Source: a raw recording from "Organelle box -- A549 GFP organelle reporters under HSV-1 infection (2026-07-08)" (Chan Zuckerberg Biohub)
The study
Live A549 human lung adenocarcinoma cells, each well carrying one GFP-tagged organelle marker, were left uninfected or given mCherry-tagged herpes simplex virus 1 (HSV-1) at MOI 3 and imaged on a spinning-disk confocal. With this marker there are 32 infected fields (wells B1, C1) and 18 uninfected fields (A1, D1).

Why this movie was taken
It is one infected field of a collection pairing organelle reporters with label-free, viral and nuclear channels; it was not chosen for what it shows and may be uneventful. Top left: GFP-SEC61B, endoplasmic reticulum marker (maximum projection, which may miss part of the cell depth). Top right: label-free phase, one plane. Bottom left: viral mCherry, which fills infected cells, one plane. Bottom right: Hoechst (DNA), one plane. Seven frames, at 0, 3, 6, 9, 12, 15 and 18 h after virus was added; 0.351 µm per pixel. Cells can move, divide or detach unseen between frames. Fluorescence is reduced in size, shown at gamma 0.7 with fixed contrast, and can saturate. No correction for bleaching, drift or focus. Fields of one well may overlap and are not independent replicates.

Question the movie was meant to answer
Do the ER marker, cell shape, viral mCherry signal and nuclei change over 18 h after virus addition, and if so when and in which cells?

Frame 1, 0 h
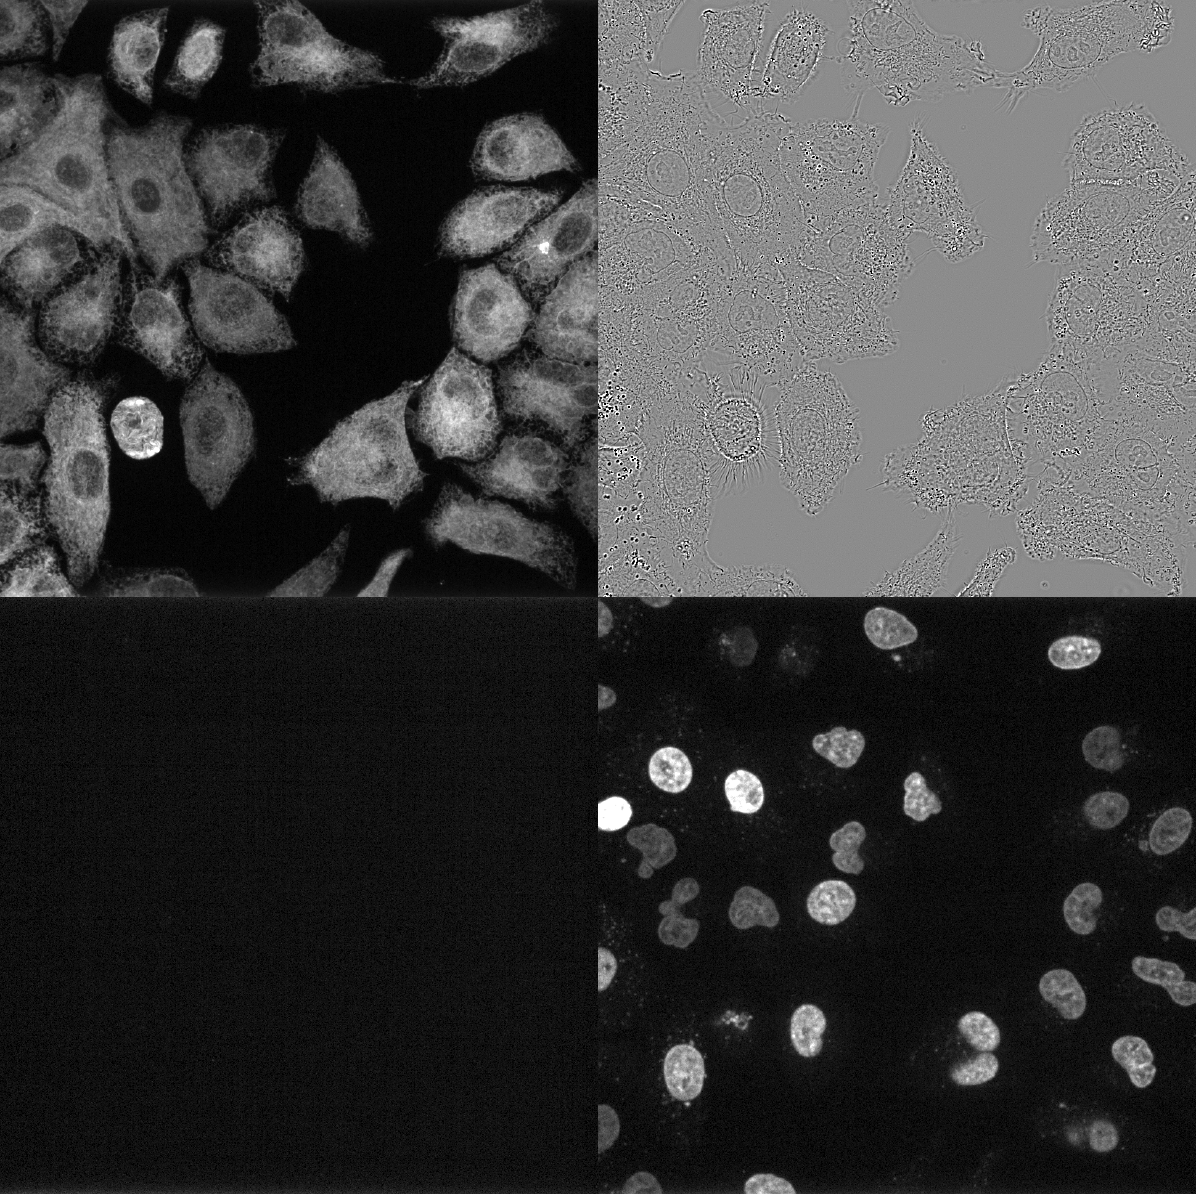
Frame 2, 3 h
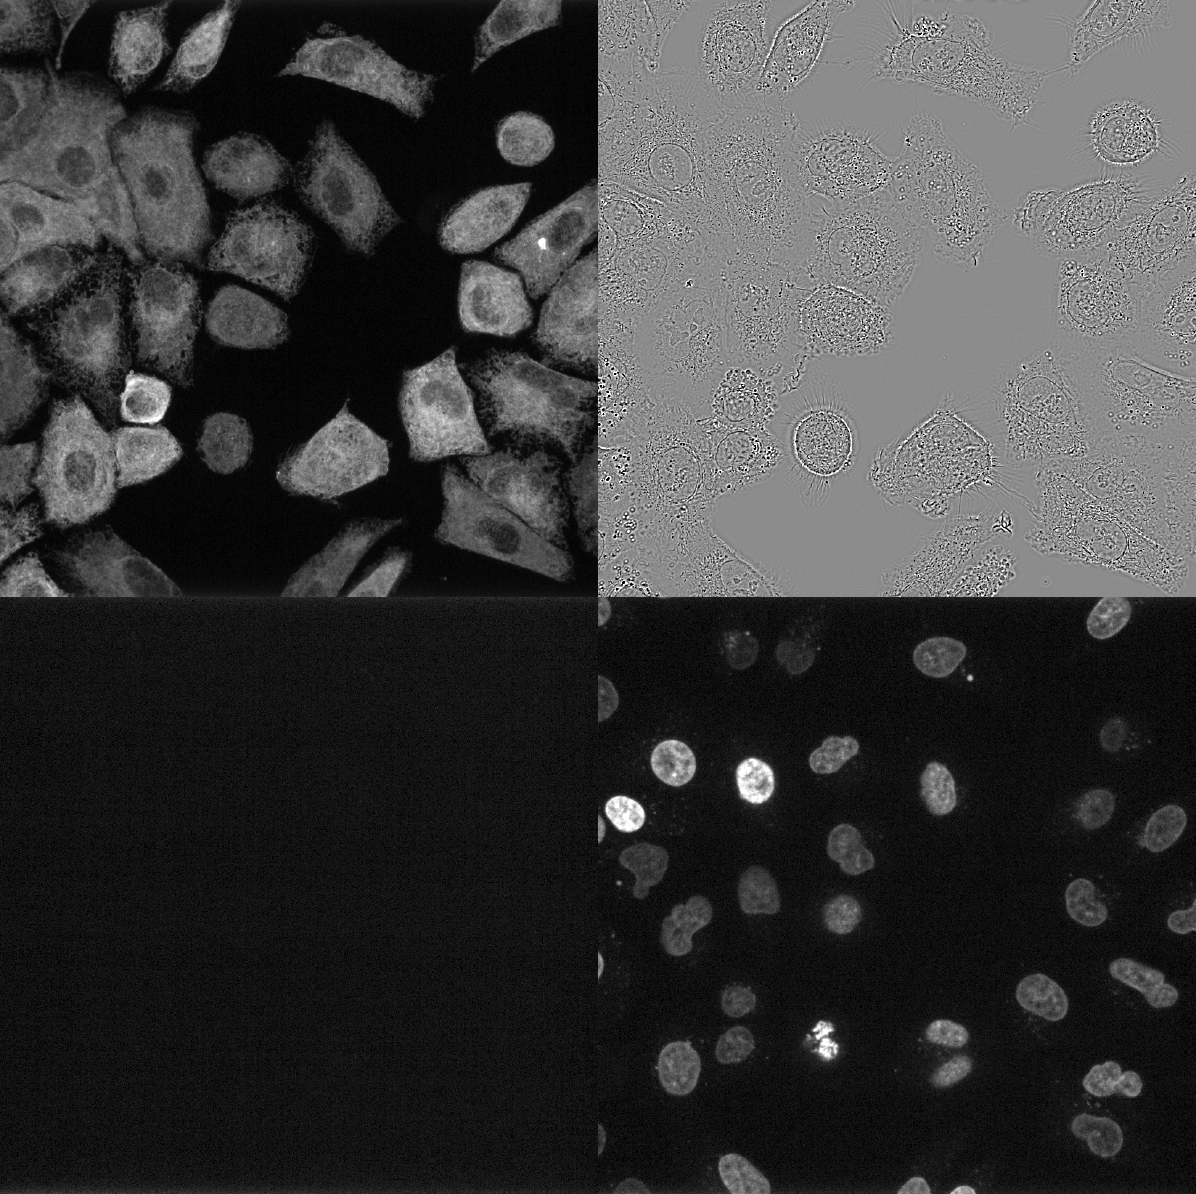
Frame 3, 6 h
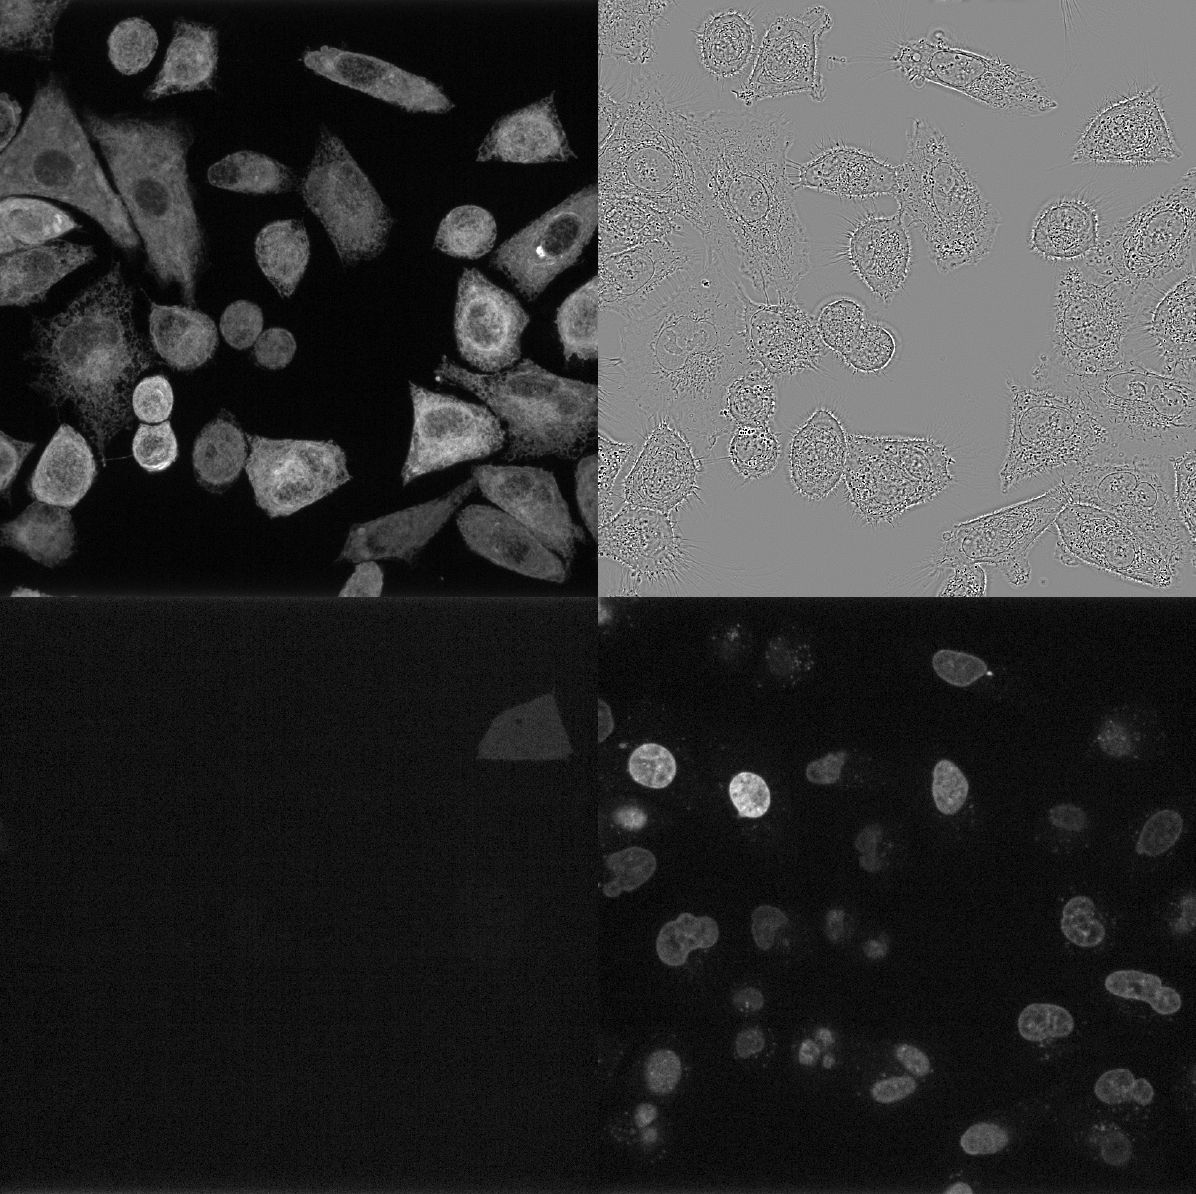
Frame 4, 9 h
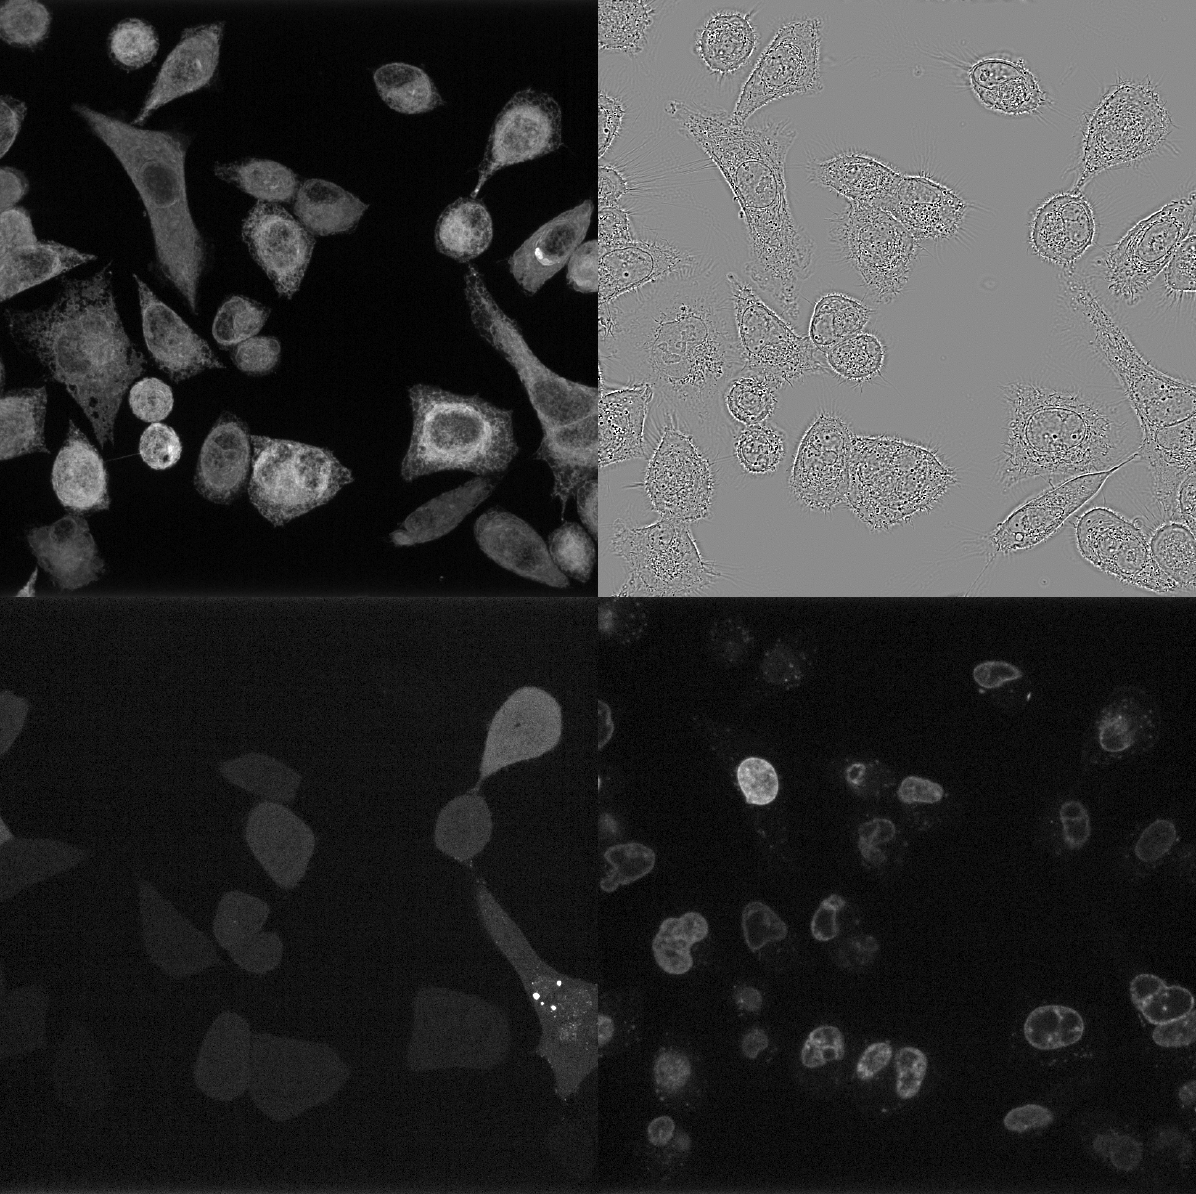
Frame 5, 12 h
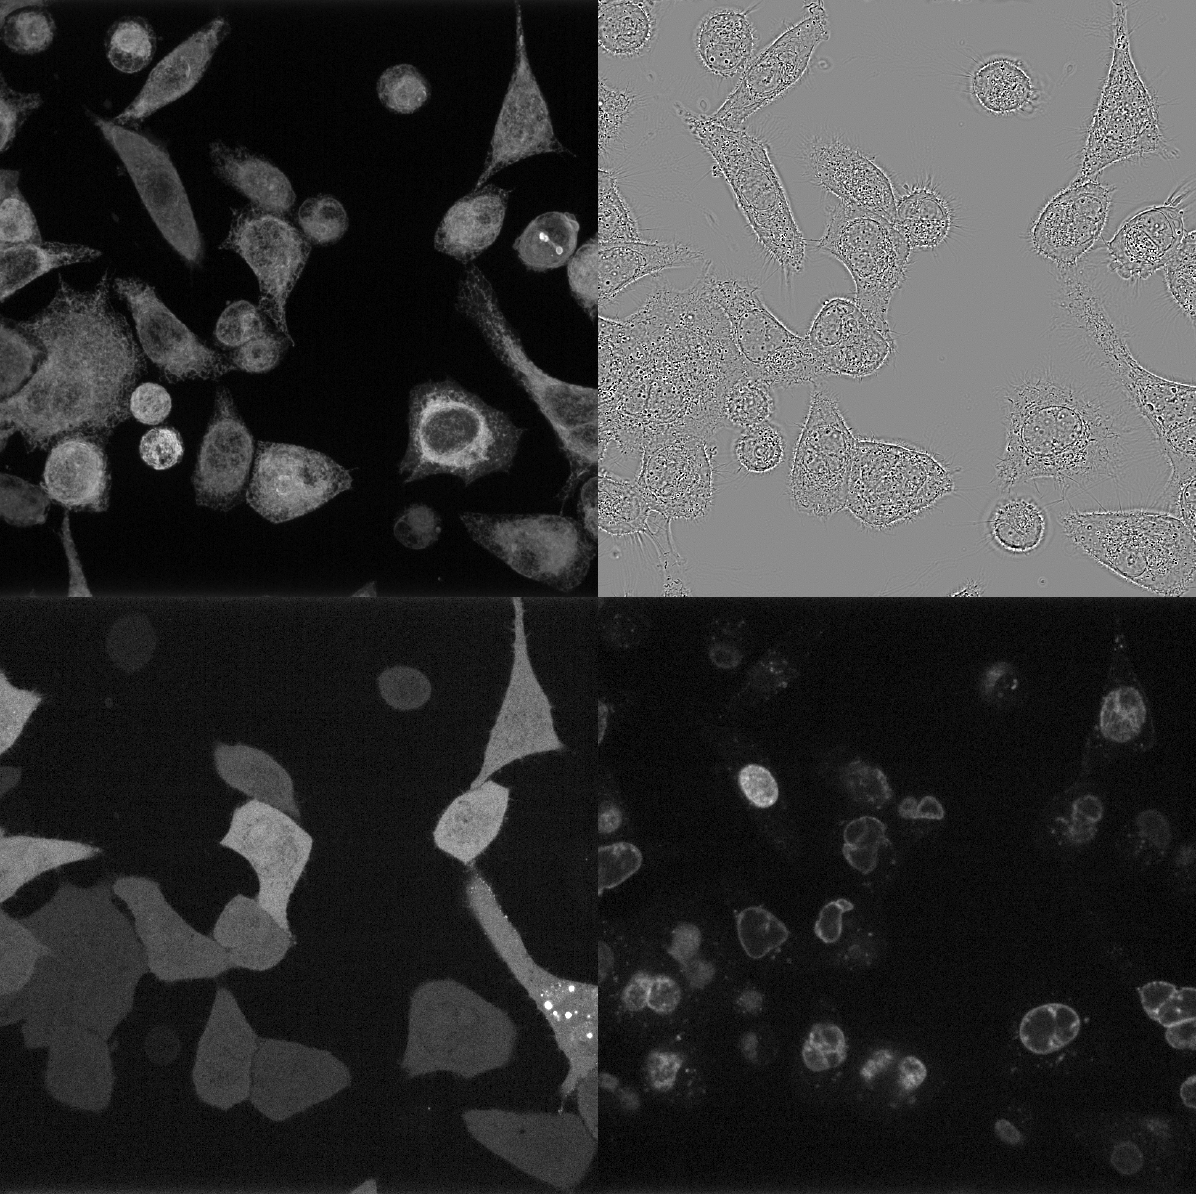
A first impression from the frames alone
SEC61B puncta may track how much GFP-SEC61B a cell carries, not its viral reporter level. Frames: the left cell of the lower pair has clearly dimmer SEC61B than its partner from 0 h onward. At 15-18 h it keeps smooth ER despite brighter mCherry. Its SEC61B-rich partner, and the SEC61B-bright lower-left and square cells, form puncta or strands. Inference: tag load could sensitise ER to clumping during infection, or puncta in dim cells could fall below detection. This offers an alternative to the notes' reading of a mismatch in infection stage. Knowledge: overexpressed tagged ER membrane proteins can reorganise ER. Few cells are compared here.

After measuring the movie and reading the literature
Endoplasmic reticulum spots not explained by marker brightness
In cells infected with herpes simplex virus, late bright spots of the endoplasmic reticulum marker appeared as often in marker-dim as in marker-bright cells (7 and 7 of 59 cleanly outlined cells), so one striking pair of neighbours does not show that the spots depend on marker amount, although a small or moderate effect is still possible.

Late in HSV-1 infection some A549 cells gather GFP-SEC61B, an endoplasmic reticulum (ER) marker, into bright puncta and strands near the nucleus. The first reader saw a SEC61B-dim cell stay smooth despite more viral mCherry than its bright, punctate partner, and proposed that puncta follow how much tagged protein a cell carries.

What is missing comes first. GFP at 0 h was measured only in the four named cells, untagged cells were not stained, and power is modest (60% for a correlation of 0.3). The question is therefore narrowed rather than closed.

The pair is real: GFP 164 against 429 at 0 h, mCherry 222 against 137 at 18 h, local contrast 0.25 against 1.17. Detection does not explain it, because punctate cells scaled to the dim level keep their score. Nor does a simple delay, since mCherry starts similarly in both. But the brightest of the four cells shows only strands and fine texture.

Among 59 cleanly outlined infected cells in four movies, 14 are punctate: 7 in the bright half, 7 in the dim half (GFP rho -0.01). By mCherry third the counts are 1/20, 7/19 and 6/20 (rho 0.36, p 0.005). The uncleaned set of 93 agrees (0.085 and 0.33). In 48 cells traced to 9 h, mCherry predicts later puncta (0.43, p 0.002) and GFP does not detectably (0.16, interval -0.13 to 0.42).

Some results go the other way. Automatic outlines in 85 cells give GFP 0.22 (p 0.042), mostly from B1_0, and mCherry only 0.23. The mCherry relation is strong in two movies, absent in B1_3 and negative in some analyses of C1_7. So mCherry is a rough and inconsistent guide, and a small or moderate load effect survives.

Infection association is clearer: with identical outlines 18 of 86 infected cells are punctate at 18 h against 3 of 81 uninfected, though C1_7 and B1_0 are only modestly above control. Maximum projection can merge strands over the nucleus into spots and cannot place them inside it, but controls share it. Bleed-through is unlikely: in 24 of 24 punctate cells the two fine textures do not match.

There is no paper with the record. ER condensation at the nuclear rim in HSV-1 infection is cited as known in the nearest paper opened (PMC9262197); ER reorganisation by overexpressed ER proteins is known without infection (PMC2737311).

Seen: the pair's contrast, and puncta in both dim and bright infected cells. Untested: their cause. These four fields do not support tag load as the main determinant.

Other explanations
1. Tag load sensitises the ER (reader's inference). For: the pair; automatic outlines 0.22, p 0.042; B1_0 0.59; high-mCherry third 0.36 (not significant); nuclear-disc measure in C1_7 0.67, p 0.001. Against: 7 and 7 of 59 clean cells; rho -0.01 there; 9 h GFP not predictive; discs also give 0.25-0.28 in uninfected 18 h cells (not significant), and 0.54, p 0.032 in B1_0 at 0 h before puncta, so that measure is partly geometric; C1_7 whole-cell values are -0.07 to -0.20. As main cause about 20%.
2. Puncta in dim cells undetected. Against: attenuation test, dim punctate cells. About 3%.
3. Infection-stage mismatch. For: 1 of 20 low-mCherry cells punctate against 13 of 39 others. Against in this pair: same mCherry onset, dim cell brighter later, altered Hoechst. mCherry level is not a late-gene clock, so true stage is untested. Likely a contributor to the population (about 50%, compatible with the main explanation), poor for the pair.
4. Projection or rounding. The GFP is a maximum projection: it can stack strands above and below the nucleus into apparent puncta, cannot say inside or on the nucleus, and may miss depth. Against as sole cause: uninfected controls share the projection (3/81); smooth rounded infected cells exist; area does not predict spots (rho 0.03). About 10%.
5. Bleed-through of mCherry. Against: pixel correlation of the two fine textures is -0.23 to 0.12 in 24 of 24 punctate cells, median -0.05. About 1%.

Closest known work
Nearest opened: PMC9262197 (passages), X-ray tomography of HSV-1 organelle remodelling; its introduction cites condensation of the ER around the nuclear rim in HSV-1 infection as known (Maeda 2017). Same: late ER change near the nucleus. Differs: no SEC61B puncta, no reporter-load test.
PMC2737311 (passages): overexpressed ER proteins form organised smooth ER; earlier work blamed weak GFP-GFP contact, including Sec61 fusions, which this paper disputes. Same: the artefact the reader invoked. Differs: no infection.
PMC7948757 (passages): HSV-1 timestamp reporter staging single cells. Differs: passages seen do not cover ER puncta.
PMC6080407 (passages): electron microscopy of HSV-1 virions in perinuclear space and ER. Differs: no reporter.
PMC8229525 (passages): VAP proteins in pseudorabies egress; not close.
PMC5446647 (Maeda 2017): not in the open collection, not read.
What is left as new: only an inconclusive-to-negative test of reporter load; I found no open paper making it.

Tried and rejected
- High-pass index without noise correction: inflated in dim cells; replaced by spots above 0.4 local contrast and 4 noise SDs.
- Nuclear-disc measure: noisy, with edge effects and baseline means of 0.8-1.9% at 0 h; its results for and against are listed as evidence. The printed 'median' there is a mean.
- My first infected count (24 of 109) used hand-placed seeds while controls used automatic ones; replaced by identical outlines, 18 of 86 against 3 of 81.
- 14 cells with poor or overlapping outlines, and edge cells, were removed for the clean set; the list was chosen by eye after the first results, so it is not blind.
- Tracking to 0 h not attempted; 58 of 109 cells tracked to 9 h.
- Third control D1_8 not opened (limit).
- Many correlations were run without multiple-test correction; cells in a field are not independent.

